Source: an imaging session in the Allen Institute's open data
# Somatostatin cells that hold back for flashed pictures and pour out for a film

For an hour a mouse watched eight photographs it had never seen before, and most of the somatostatin interneurons recorded in its primary visual cortex did very little. Judged on that hour alone, they would have passed for weak or poorly labelled cells. Then a short film began, and within about four seconds the population was intensely active. Twelve of the 15 cells reached about twice the highest level they had shown in the whole preceding hour, or more. One cell did the reverse: it had been among the busiest in the field, and the film all but shut it off.

The session shows how much of these cells' range can lie unused while an animal works with briefly flashed images. It also shows that neighbours carrying the same genetic label can follow opposite rules. All measurements below come from one field in one mouse. Results from other work are named as such, and the mechanisms are proposals.

## The cells and the experiment

Somatostatin (Sst) interneurons collect excitation from nearby pyramidal cells and return inhibition, largely to pyramidal dendrites. Their excitatory synapses facilitate, growing stronger during a train of spikes, so the inhibition they deliver comes with a delay (Stachniak and colleagues, 2023, in barrel cortex). They also trade inhibition with VIP interneurons. In visual cortex, Sst cells favour strong, high-contrast stimuli and VIP cells favour weak ones (Millman and colleagues, 2020). Experience matters too: layer 4 Sst cells become more active as a grating grows familiar over days, and respond less when it is swapped for a new one (Hayden and colleagues, 2021).

Here, 15 Sst-labelled cells were imaged 290 micrometres deep, around the lower part of layer 2/3, in a six-month-old male. They expressed the calcium indicator GCaMP6f, which tracks firing but misses sparse spikes. Signals are given as a percentage of resting fluorescence, background included, which understates the responses of dim cells. A little screen light reached the microscope from 10 to 255 ms after each nominal image onset, confirming the timing. It was subtracted along with the glow of the surrounding tissue.

The mouse had learned to lick for water when a repeating picture changed. Each picture appeared for 250 ms, followed by 500 ms of grey, and 151 of the 4,800 scheduled flashes were left out. This was its first day with this set of pictures. It caught 54 of 60 changes in the first 40 minutes, while also licking prematurely very often, and only 18 of 98 in the last 20. Five minutes of grey screen came before and after the task. The session ended with ten showings of a 30-second film that required no response.

## 1. The film recruits inhibitory cells that the pictures leave idle

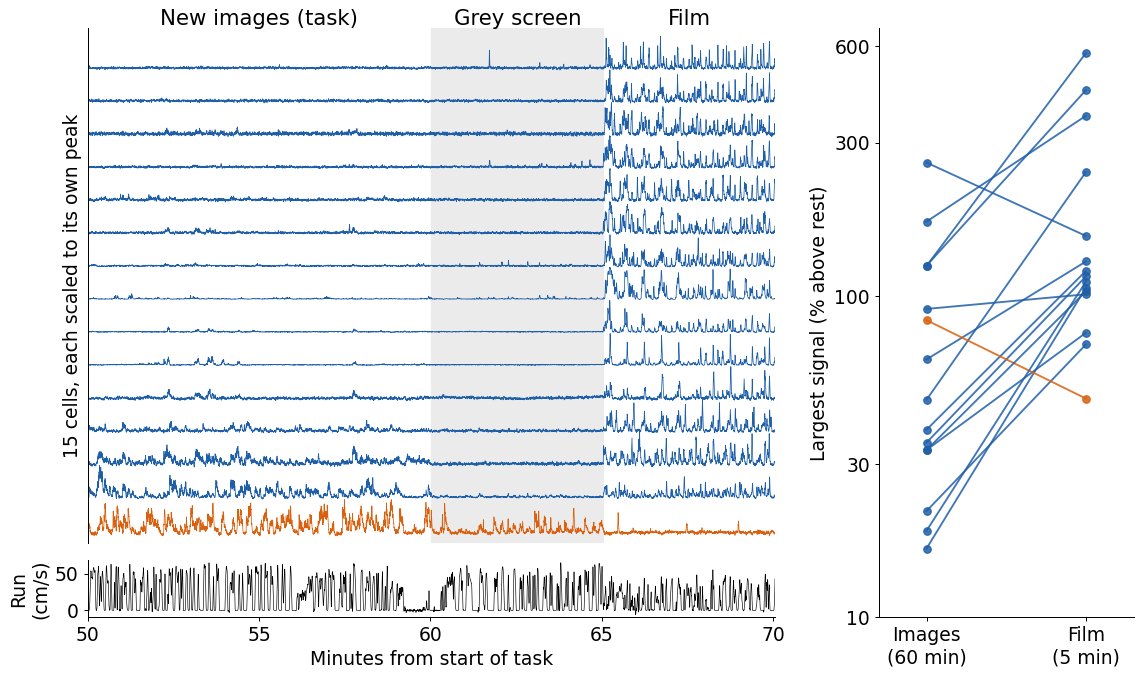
The traces show the end of the task, the grey screen and the film. The cell in orange is the exception, called the fast cell from here on. Among the other 14, the median cell was clearly above its noise for 1 to 2% of the task and 36% of the film. It produced 2.4 calcium transients a minute during the task and 16 during the film, and their width at half height doubled from 0.36 to 0.70 seconds. The strongest cell reached about 570% above rest in the film, against 124% at its best moment among the pictures.

The cells also came on together. At least half of the 14 were active at once for 37% of the film but no more than about 0.2% of the task. They followed the film's content, with a median correlation of 0.61 between showings, well above that of time-shifted traces. Two cells with no dependable response to any picture answered the film with peaks above 100%.

Averaged over time, the median cell sat 15% above its grey-screen level during the film and 0.4% above it during the task. Counting only the stretches when its favourite picture was being flashed raised the task figure to just 4%. The mouse ran for a similar share of both periods, 56% and 60%, and the gap remained when running, pupil size or eye position was matched. The brain moved no more during the film than late in the task. The cells' resting glow brightened slowly over the session, but the gap was as large against the last ten minutes of the task, so drift does not explain it.

The rule was not universal. Besides the fast cell, the cell with the largest picture responses also did less for the film, peaking near 150% against 260% among the pictures. Six cells were barely visible at rest and may have been found only because the film lit them up, so the sample probably favours film-driven cells.

One possible contributor is that a continuous, moving scene keeps pyramidal cells firing long enough for their synapses onto Sst cells to facilitate fully, while a quarter-second flash does not. Novelty may add to the gap, since new pictures drive VIP cells in this task (Garrett and colleagues, 2020) and VIP cells inhibit Sst cells. The mouse had probably seen the film in earlier sessions. Content, duration, motion, familiarity and task demands all changed together, so this session cannot say which mattered most.

## 2. Responses to pictures are selective, lopsided and sustained

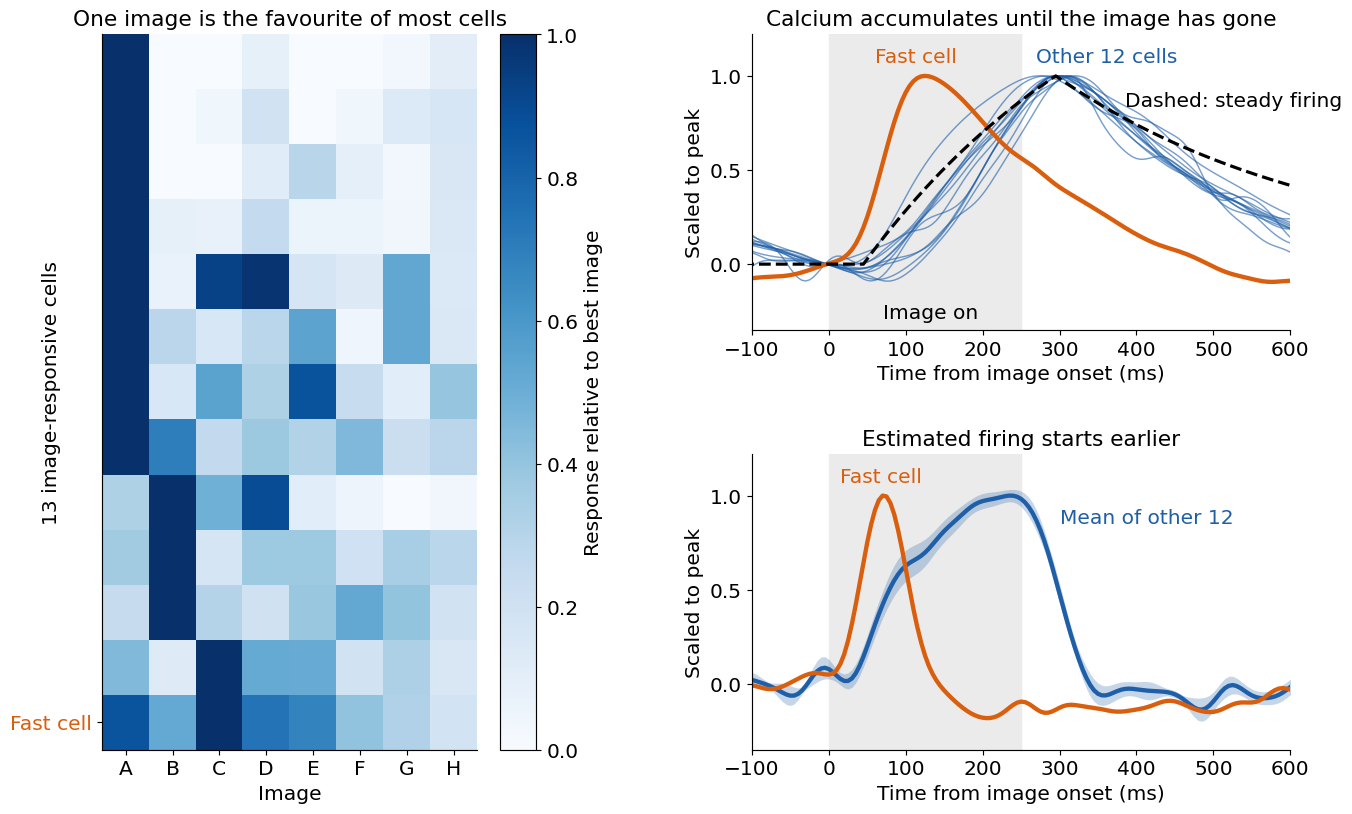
Quiet did not mean unresponsive. Thirteen cells responded reliably to a preferred picture, when the preference was chosen on half the presentations and tested on the rest. Their response sizes ranged from 2% to 66%, with a median of 9%. Eight of the 13 preferred the same picture, three preferred a second and two a third. The other five pictures were no cell's favourite. Four cells responded almost only to the popular picture, scoring 0.81 to 0.95 on a sparseness scale where 1 means a single effective stimulus. From one flash, the population identified the picture 44% of the time, against 12.5% by chance.

Local Sst activity was therefore very uneven across scenes. A plausible reason is that these neighbours draw on overlapping pools of pyramidal cells, which view the same part of the screen, and that one picture happened to drive that pool especially well. The cells were not simply copies of one signal, because their flash-to-flash fluctuations were mostly only weakly correlated.

The calcium signals rose slowly. The 12 responsive cells other than the fast cell reached half their peak 120 to 220 ms after image onset, with a median near 170 ms. They peaked at 275 to 320 ms, just after the picture had gone. Much of this slowness comes from calcium accumulating. A cell firing steadily from 50 to 300 ms would reach half height near 150 ms and peak at the same time as these cells did.

With that accumulation allowed for, their estimated firing reached half its maximum by about 80 ms and lasted through the flash. It did build: in the median cell, the rate from 60 to 160 ms was about 60% of that in the following 100 ms. Eleven of the 12 fired hardest at 200 to 265 ms, and one broadly tuned cell at 100 ms. The build-up fits facilitating input, and suggests inhibition that starts fairly promptly and is strongest towards the end of the picture.

## 3. Some cells mark a change, while others wait for repetition

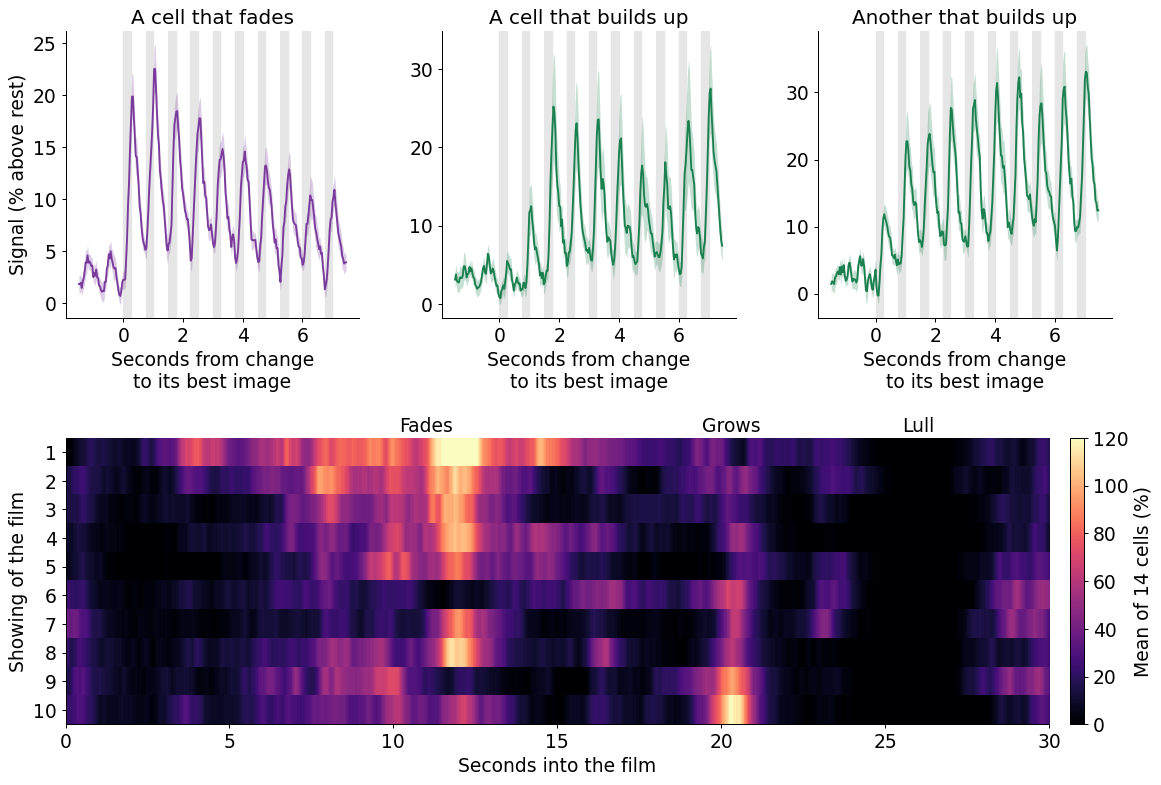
The upper panels follow three cells through the ten flashes after a switch to their favourite picture. Across all pictures, three cells responded 1.3 to 1.6 times as strongly to the change as to the fifth to tenth flashes. These numbers allow for calcium left over from the previous flash. The fast cell's brief early response showed a similar advantage.

Two other cells did the opposite. One barely noticed its favourite picture on first appearance, responding with 3%, but gave about 15% on the later flashes. The other rose from 8% to 21%. Most of the growth came within two further flashes, or 1.5 seconds. Both the fading and the build-up appeared whether the mouse caught the change or missed it. Both survived accounting for running, pupil size, gaze, licking and brain motion. The remaining cells showed weaker or uncertain effects.

Sst cells are known to split in a similar way during sustained stimulation, with 68% depressing and 32% sensitizing in one study (Heintz and colleagues, 2022). Here the split carries across half-second blanks, with natural pictures, during a task. The balance among the inhibitory cells thus shifts in the first seconds after each change. As a guess, the fading cells inherit a change response from pyramidal cells, while the building cells are held down by VIP cells until the picture has repeated.

Simple fatigue is an incomplete account. A skipped flash should let a tired pathway recover, yet two of the fading cells responded about 20% less after an omission. In those same two cells, the advantage of the change flash was not significant for the favourite picture taken alone. Nor did the build-up last indefinitely. In all six very long runs of its favourite picture, one building cell fell back, on average to half its earlier response after 40 to 60 flashes.

## 4. The film response halves, and depends on where the eye points

The lower panel of the same figure shows the 14 film-driven cells across the ten showings. Their mean signal was 43% on the first showing, 29% on the second and about 20% from then on. Every one of the 14 was more active on the first showing than on the average of the last eight, and the population's drop remained when eye position was matched.

The decline was uneven. Between the first three showings and the last three, the response to the stretch from 7 to 15 seconds fell from 66% to 35%. The response to a moment near 20 seconds grew from 30% to 66%, rising in 12 of the 14 cells. Bleaching or a uniform loss of excitability could not produce both. With the eye in a similar position the fall was smaller, from 65% to 42%, and adaptation of particular inputs could explain that part. The growth is harder to interpret, because it also tracked pupil size and eye position, and these stretches were picked out after seeing the responses.

Gaze appeared to matter a good deal. The large peak near 12 seconds measured 51% to 131% on eight showings. It shrank to 6% and 16% on the two showings when the eye was turned furthest to one side. It was largest on the first showing, when the eye was turned furthest the other way, so gaze alone could account for this peak's apparent fading. Across the film's active stretches, showings with more different eye positions gave more different activity patterns (correlation 0.27, beyond all of 1,000 shuffles). These cells probably depend on what falls on a particular patch of retina, so a shift of gaze can remove their drive.

## 5. One cell behaves like a different class

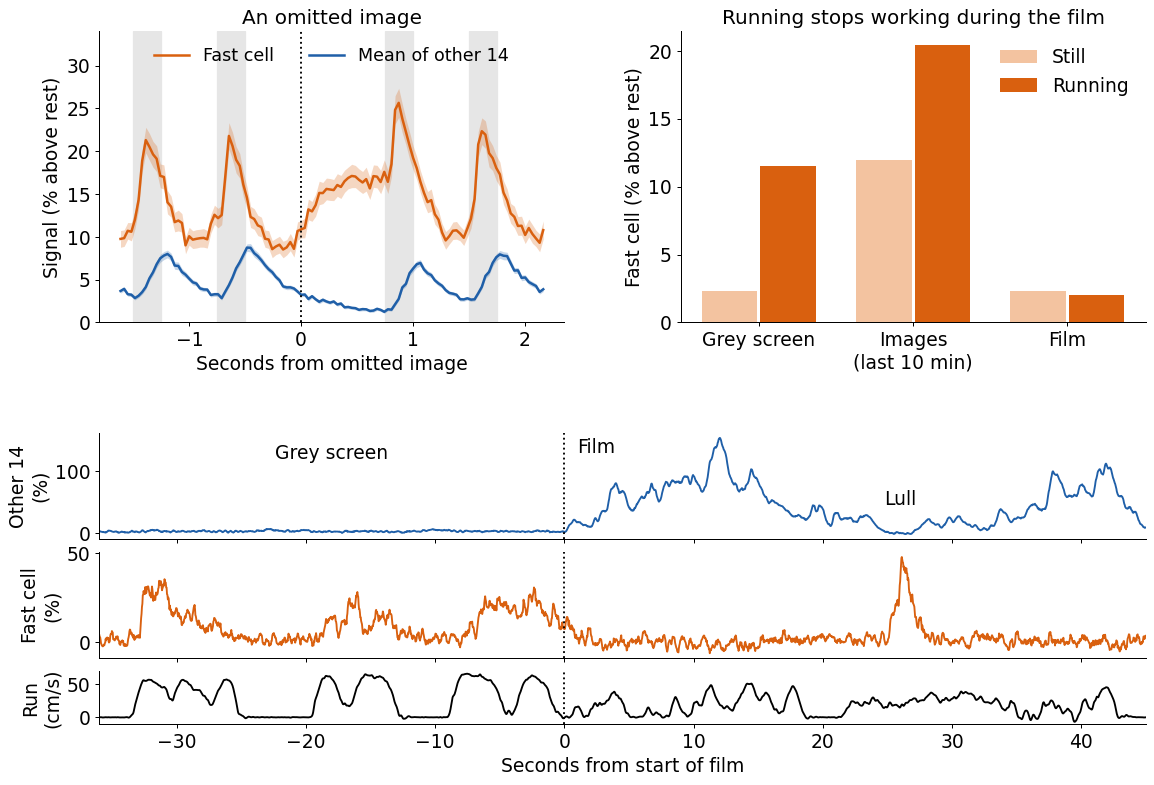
The fast cell's signal reached half height at 65 ms and peaked at 120 ms, then declined while the picture was still on, implying a short burst of firing at picture onset. It responded to all eight pictures and was the least selective cell in the field. It was also the only cell whose activity rose when a flash was omitted, climbing from about 9% to 17% through the gap while the others decayed or stayed flat. The rise was clear during steady running but small and uncertain in the 22 omissions when the mouse stood still. It may therefore reflect a running-related drive emerging once the after-effects of the last picture wear off. It need not signal a violated prediction.

On the grey screen, running lifted this cell from 2% to 12%. During the film the effect vanished, and the cell stayed near 2% whether the mouse ran or not. Its only large bursts came in a lull around 26 seconds, when the other cells fell silent. They occurred on just three showings, the three on which the mouse was moving fastest at that point. When the film ended, the cell burst to 77% within a second, although this could be observed only once. Its immediate neighbour shared none of this pattern, which argues against a local optical artefact.

The cell seems to need both an excitatory drive linked to running and release from something the film switches on. Inhibition from the surrounding Sst cells is one candidate, although no connection was measured. Sst cells inhibit other interneuron classes but largely spare one another (Pfeffer and colleagues, 2013), so that explanation fits best if this is not a typical Sst cell. Running-related activity, suppression by strong stimuli and ramping during omissions are all described for VIP cells, though the ramping is seen mainly with familiar pictures (Garrett and colleagues, 2020; Millman and colleagues, 2020). This mouse line also labels some fast-spiking parvalbumin cells, 6 to 10% of labelled cells in most cortical layers and about 3% in layer 2/3 of visual cortex (Hu and colleagues, 2013). That could explain the speed. Whether this is an unusual Sst cell or another type altogether remains open.

## 6. Running amplifies vision but rarely replaces it

For most cells, running did almost nothing on a grey screen. Apart from the fast cell, only one rose appreciably, by about 4 percentage points. The rest changed by about one point or less, or fell slightly. With pictures on the screen, all 13 responsive cells gave larger average responses during running than during stillness within the same run of flashes. At least six did so convincingly, by factors of about 1.3 to 2.7. During the film, the median signal of the 14 film-driven cells was 21% while running and 7% while still.

That film figure overstates the effect, because the mouse's running was itself tied to the film. It ran at 19 to 54 cm/s around the eleventh second of every showing, and nearly stopped around the fifth second on nine of ten. Compared at the same moments of the film, the signal was 16% while running and 10% while still. Scene and movement were entangled even during supposedly passive viewing.

The boost agrees with earlier findings that running raises Sst responses to large stimuli (Dipoppa and colleagues, 2018). In that study, however, running also raised most Sst cells' activity on a grey screen, which was not seen here. These cells may receive the running signal largely second-hand, through visually driven pyramidal cells whose gain has risen.

## 7. The cells report the screen and say little about the decision

A single flash of population activity distinguished a change from the preceding repeat moderately well, scoring 0.75 on a scale where 0.5 is chance and 1 is perfect. It did not distinguish the 72 caught changes from the 86 missed ones. Activity in the first 290 ms, ahead of the typical lick at 400 ms, already scored about 0.7 for the change but only 0.45 for the outcome, and no individual cell differed reliably. This held even though most misses came after the mouse had largely stopped working.

Premature licks told a similar story. Early activity on 444 repeated flashes that drew a lick was barely distinguishable from that on 1,402 that did not, scoring 0.53. The mouse's own running, which slowed before a lick, did better at 0.60. At this site the Sst cells appear to signal a change whether or not the mouse acts on it, though 15 cells could easily miss a small decision signal.

An hour of exposure also failed to unlock the population. For the 14 film-driven cells, the mean response to the first ten flashes of each picture was 4.1% in the first 40 minutes and 4.4% in the last 20. Such growth as there was came early, from about 3% in the first 20 minutes, as the mouse began to run more and its pupil widened. If familiarity strengthens these cells' responses, as it does for gratings, the change probably takes longer than one session.

## What the session suggests

In this patch of cortex, a brief new picture recruited a small and picture-specific part of the available Sst activity, and the mix of cells supplying it shifted as the picture repeated. A continuous film recruited nearly all of the recorded cells together, and all but silenced the one that had been quickest to answer the flashes. One reading is that pyramidal dendrites are left relatively free of Sst inhibition when something new and brief appears, and come under much heavier control during sustained input. Showing the same cells long-lasting pictures and brief film fragments, both familiar and new, would help reveal whether time, motion or familiarity releases that reserve.

